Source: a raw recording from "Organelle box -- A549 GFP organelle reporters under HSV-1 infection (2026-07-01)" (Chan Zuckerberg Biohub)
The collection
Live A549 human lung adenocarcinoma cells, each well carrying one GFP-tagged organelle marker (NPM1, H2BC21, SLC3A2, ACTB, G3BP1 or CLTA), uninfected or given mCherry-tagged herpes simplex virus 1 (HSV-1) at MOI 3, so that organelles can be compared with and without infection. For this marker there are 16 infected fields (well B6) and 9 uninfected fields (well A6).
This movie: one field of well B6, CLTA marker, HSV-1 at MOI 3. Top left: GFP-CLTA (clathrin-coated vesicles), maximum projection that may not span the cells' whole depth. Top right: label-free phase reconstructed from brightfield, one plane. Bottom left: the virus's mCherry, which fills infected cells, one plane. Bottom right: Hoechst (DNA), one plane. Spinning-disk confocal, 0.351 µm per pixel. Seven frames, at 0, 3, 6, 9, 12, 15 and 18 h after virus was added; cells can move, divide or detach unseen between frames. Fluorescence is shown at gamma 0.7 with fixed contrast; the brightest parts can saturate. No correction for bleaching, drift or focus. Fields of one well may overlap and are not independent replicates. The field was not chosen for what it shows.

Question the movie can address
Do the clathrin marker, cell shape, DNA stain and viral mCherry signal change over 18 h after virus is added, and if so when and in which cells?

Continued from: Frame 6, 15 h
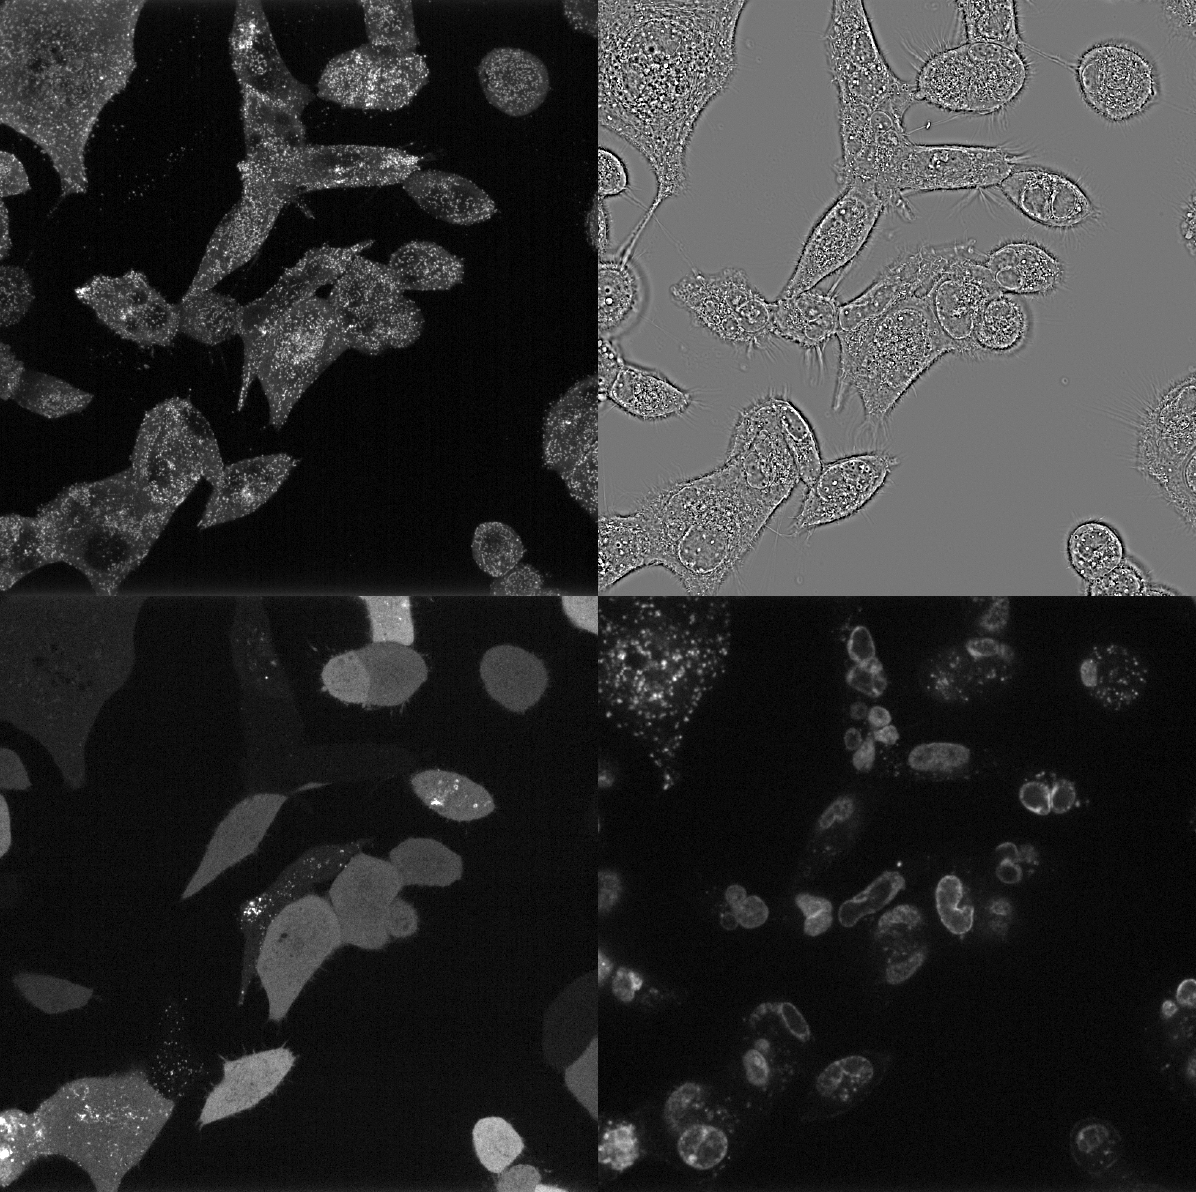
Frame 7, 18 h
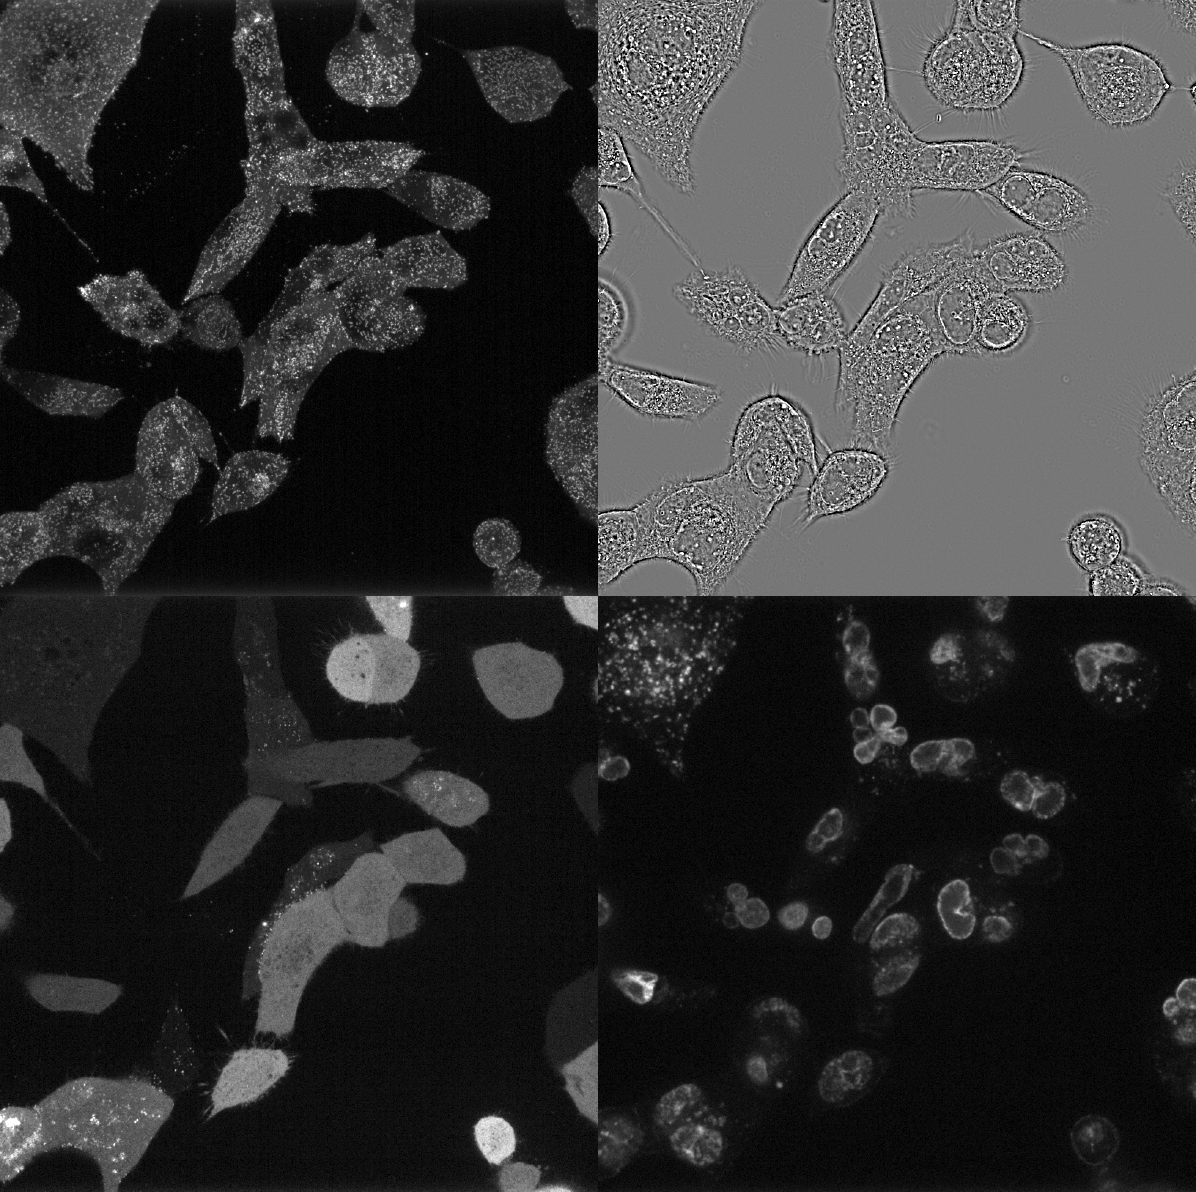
Viral gene expression is still reaching late cells, and one of them links reporter and nuclear change in time. The horizontal colony cell, barely positive at 15 h, now fills with mCherry, while its smooth oval nucleus has become lobed, with Hoechst rims around dark interiors. That fits growing replication compartments, although focus may contribute. A cell near the left edge now has a bright, angular Hoechst rim, suggesting stronger chromatin condensation against the nuclear envelope.

Infected cells can still remodel their shape. The isolated upper-right cell has spread between tethers while brightening, the teardrop cell has lengthened toward the lower spindle cell, and that spindle cell has shortened. Cytoskeleton and adhesions therefore still work, with no clear lysis.

Two retracted cells left of the central cluster remain without clear mCherry, so retraction and reporter remain imperfectly matched. Clathrin puncta persist, and the lower spindle cell keeps its cluster; elsewhere compact clusters are few, so coats are redistributed rather than lost.

Three uninfected fields at this time show none of this: they have no cell-filling mCherry, keep compact clathrin clusters and show no comparable run of rim-bounded, cleared nuclei, and their sheets have filled in to about 87 to 97% cover, against 35% here. The changes therefore go with the infected well, though one well of each is not proof that HSV-1 causes every one.

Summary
Clathrin-coated vesicles carry cargo from the plasma membrane, trans-Golgi network and endosomes, while HSV-1 replicates in the nucleus and alters the cell around it. At 0 and 3 h these A549 cells were mostly flat, some divided, and GFP-CLTA formed scattered puncta with juxtanuclear clusters. By 6 h many cells had retracted or rounded, leaving retraction fibres and clathrin specks behind, although viral mCherry was barely detectable in three cells. A minority filled with mCherry at 9 h and most by 12 h; late cells joined at 15 and 18 h. This spread probably reflects differences in infection timing, dose or reporter detectability. Hoechst rims around darker nuclear interiors became common from 12 h, consistent with replication compartments pushing chromatin aside, as in other cells (PMC6832731). Positive cells kept clathrin puncta and still changed shape at 18 h, without clear lysis. Most compact juxtanuclear clusters dispersed, but the lower spindle cell had one from 12 h on, so trafficking membranes were probably reorganised unevenly. Puncta alone cannot show whether endocytosis still works.

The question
Yes for all four, with limits. Cell shape changed first: cover fell from 71% at 3 h to 50% at 6 h and 35% by 12 h, across many cells, some never clearly mCherry-positive. The isolated pair was round from the start and is no evidence. Viral mCherry was faint in three cells at 6 h, clear in about nine at 9 h, then spread through 18 h. Hoechst rims appeared in a few nuclei by 9 h and in many at 15 and 18 h, mainly in positive cells. Compact clathrin clusters fell from 17 at 0 h to 8 at 6 h and 4 at 18 h, while puncta density held; rounding and maximum projection could hide some clusters. Two other infected fields behaved alike. Three uninfected fields instead kept spreading to 87 to 97% cover, continued dividing, kept or gained clusters and showed no viral mCherry. Their nuclear Hoechst also dimmed, by roughly 20 to 40% against 55 to 65% in infected fields, so dimming is partly not viral. With one well of each, the movies support infection as the likely cause but do not prove it.

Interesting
1. Retraction preceded detectable mCherry in many cells and was absent from uninfected fields. Early viral proteins may disrupt cytoskeleton or adhesion before the reporter accumulates, or the inoculum itself may act. The order is clear; the mechanism is uncertain. Compare UV-inactivated virus and replicate wells, and stain for ICP4.

2. Two touching rounded cells in the central cluster at 9 h became one round cell at 12 h and an evenly mCherry-filled teardrop with two nuclei at 15 h. Virus-induced fusion is possible; a binucleate cell with the neighbour moving away could look the same. Confidence is low to moderate. Image every 10 minutes with a membrane marker and mixed cytoplasmic labels.

3. Two retracted cells left of the central cluster never became clearly mCherry-positive by 18 h, with compact, fairly even Hoechst staining rather than clear rims. One already had two overlapping nuclear bodies at 12 h, which lay apart at 18 h. Abortive infection, late infection or apoptosis could explain this; confidence is low. Combine viral DNA FISH with caspase imaging and z-stacks.

4. The horizontal colony cell's nucleus went from smooth and oval to lobed, with rims, as mCherry rose between 15 and 18 h. Replication compartments may deform nuclei quickly. I am moderately confident in the coincidence, less in the cause. Image every 15 minutes with labelled ICP8 and lamin.

